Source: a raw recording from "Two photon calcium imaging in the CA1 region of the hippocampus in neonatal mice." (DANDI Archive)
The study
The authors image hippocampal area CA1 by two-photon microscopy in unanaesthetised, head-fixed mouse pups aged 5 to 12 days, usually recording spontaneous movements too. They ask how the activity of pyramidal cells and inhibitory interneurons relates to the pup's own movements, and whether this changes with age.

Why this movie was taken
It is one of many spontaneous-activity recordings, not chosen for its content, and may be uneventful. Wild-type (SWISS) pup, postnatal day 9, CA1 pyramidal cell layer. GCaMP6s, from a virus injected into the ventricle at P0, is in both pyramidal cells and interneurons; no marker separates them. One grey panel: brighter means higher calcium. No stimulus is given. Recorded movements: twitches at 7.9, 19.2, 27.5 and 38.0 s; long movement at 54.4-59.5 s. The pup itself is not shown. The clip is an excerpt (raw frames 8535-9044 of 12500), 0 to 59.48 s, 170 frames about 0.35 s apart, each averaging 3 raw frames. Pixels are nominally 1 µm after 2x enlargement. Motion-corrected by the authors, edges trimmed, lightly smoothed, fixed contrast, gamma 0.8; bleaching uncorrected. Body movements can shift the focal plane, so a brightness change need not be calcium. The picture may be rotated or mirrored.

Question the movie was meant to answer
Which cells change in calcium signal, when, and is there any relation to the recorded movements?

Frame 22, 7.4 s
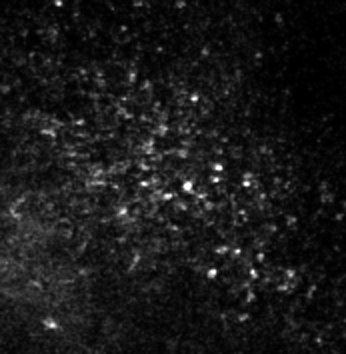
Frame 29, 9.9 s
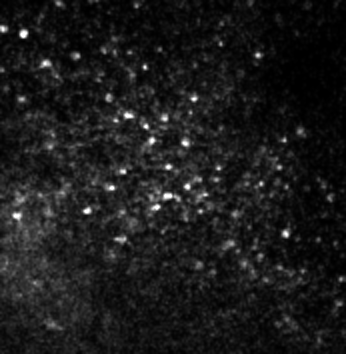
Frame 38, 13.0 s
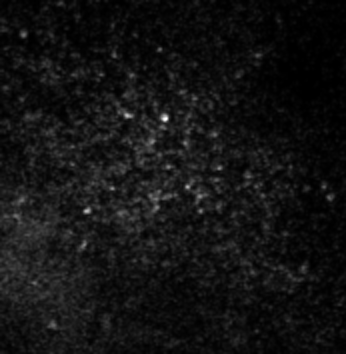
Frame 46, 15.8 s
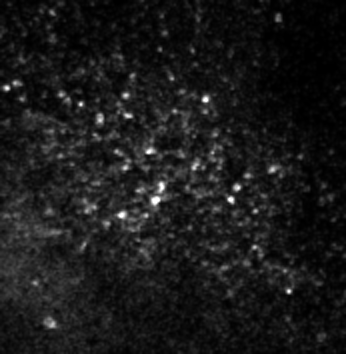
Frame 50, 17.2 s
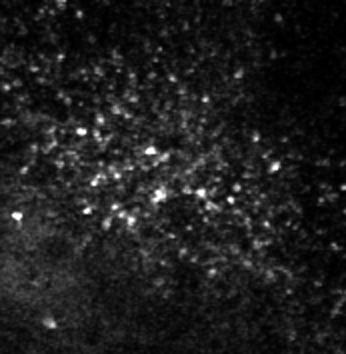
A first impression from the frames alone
One soma steps up around three of the four twitches while the rest of the network shuts down. Seen: this soma is faint at 7.4 s, brighter at 8.4 s and bright at 9.9 s. It is dim at 27.1 s and bright at 28.9 s, and it roughly doubles between 37.7 and 38.7 s. These rises bracket the twitches at 7.9, 27.5 and 38.0 s, when most other cells were fading or no longer being recruited. At 19.2 s it shows no clear step, having already been bright by 18.3 s. The population average shows no twitch response, so one cell with short-latency movement input could be hidden in it. Inference: it could be an interneuron or a pyramidal cell driven by movement feedback, and its rise as others stop would suit a cell that helps end bursts. It also rises with no twitch (44-49 s), and three coincidences picked after looking are weak evidence.

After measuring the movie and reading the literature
One bright hippocampal cell brightens around four twitches
In a nine-day-old mouse pup, one hippocampal cell that stays bright when its neighbours go quiet brightened within about a second of all four recorded twitches, but four events in one minute cannot show that twitches drive it.

What cannot be settled comes first. Whether twitches drive this cell needs all 12500 frames, and its type needs a marker; neither was available. The strictest test I could run, sliding the twitch train over all 508 ROIs, did not reach significance (P 0.07-0.10).

What is seen is clear. The field of CA1 neurons in this nine-day-old pup flashes in waves and goes dark between them. One soma is bright in the lulls and runs against the field (correlation -0.40, seventh lowest of 508). It brightens around 7.9, 27.5 and 38.0 s as the first reader said: 158 to 290, 210 to 309 and 207 to 353 units, with flat surroundings.

The reader's one negative case is probably a fourth positive. At 17.9 s a different cell, overlapping just below, lights up; its footprint hardly matches the landmark (0.26 against 0.86-0.95). Separated, the landmark stays dim until 19.4 s and rises by 20.1 s. Pixels on its far edge show the jump without unmixing. So the count is 4 of 4 twitches, in 1 cell and 1 movie.

For coupling: it is the most consistent stepper of 508 ROIs, the twitch train fits its trace best at 0-1 s, and the fit survives removal of the population signal (circular P 0.016-0.025). Against: three of the four steps are not exceptional alone, smaller rises occur without twitches near 15, 33 and 45 s, and some brightening may start at or before the twitch. Image shift, focus and texture do not explain it. Averaging and contrast could blur timing, not create the steps.

The main rival is a cell that rebounds as bursts decline, since three twitches fall near burst peaks. It fell after the other population peaks and usually fell during declines away from twitches, but after regression only two steps stand out. This rival and coincidence together are about as likely as coupling. That the cell ends bursts is not supported: the population had turned before its main jump at 7.9 and 27.5 s.

Other movies help little. The same pup's other clip excludes the cell. One ROI in another P9 pup rose at 11 of 12 twitches, without being antiphase.

The source paper already reports that movement recruits CA1 interneurons while pyramidal cells become suppressed after P9. This soma is a possible single-cell example at the transition age; what is left as new is its antiphase behaviour, in one cell.

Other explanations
(1) Antiphase with bursts, twitches happening to fall near burst peaks (19.2, 27.5, 38.0 s): about 25%. For: correlation -0.48; after regression only 2 of 4 steps stand out. Against: it fell after the 3 population peaks away from twitches or later than 2 s after one (3.9, 10.2, 50.3 s: -71, -47, -107), though at 10.2 s the cell itself peaked with the population; mean step -55 at 130 (overlapping) falling-population times; regressed circular P 0.016-0.025.
(2) Post-hoc coincidence: about 22%. For: n=4, family-wise circular P 0.07-0.10, untriggered rises. Against: random-time family-wise P 0.011, and a fourth step recovered where the reader scored none.
(3) Focus or motion artefact: about 3%. Against: shift at most 0.11 px, texture does not step with it; 5 other landmark somata do not step at most twitches, though (35,283) rises 0.37 and 0.11 at 27.5 and 38.0 s.
(4) Cross-talk: true at 17.9 s; excluded by footprint at 7.9, 27.5, 38.0 s; the 19.2 s step depends partly on demixing. About 2%.

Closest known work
Nearest: PMC9363116 (opened), same dataset: interneurons recruited after movement at P5-8 and P10-12, pyramidal cells inhibited after P9. Same: movement-linked rise with the population falling. Differs: averages of labelled or inferred interneurons. Left as new: one unlabelled P9 cell, followed twitch by twitch, antiphase to bursts, with coupling unproven.
PMC7486410 (opened): early-born CA1 GABA hub cells in adults, locomotion-modulated, but 8 of 9 recruited in synchronous events, opposite to this cell.
PMC9762703 (opened): two-photon CA1 network bursts in neonatal mice; cites twitches preceding sharp waves; no such cell in the passages read.
PMC10217913 (abstract only): somatosensory stimulation evokes early sharp waves in neonatal rats; supports a feedback route.
PMC11844635 (abstract opening only): axo-axonic cells and sharp-wave ripples; a lead, not read.

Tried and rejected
Focus or motion artefact: controls negative. Same cell in the same pup's other session: out of frame. Matching antiphase cells in 5 other movies: none, one twitch-coupled non-antiphase ROI. Burst-ending role: not supported. NMF failed once, rerun, then replaced by fixed-footprint NNLS because components shared the soma; an alternative template gave the same rises near 20 and 28.5 s. My own random-time family-wise P of 0.011 is too kind: it does not keep the twitch intervals; the circular version gives 0.07-0.10.
Processing: 3-frame averaging, fixed contrast, gamma and smoothing cannot make steps in one footprint but blur onset order and clip peaks. Excerpting cuts the record to 4 twitches; all six clips have a recorded movement at 7.9 s, so the window was placed on a movement, not on this cell.

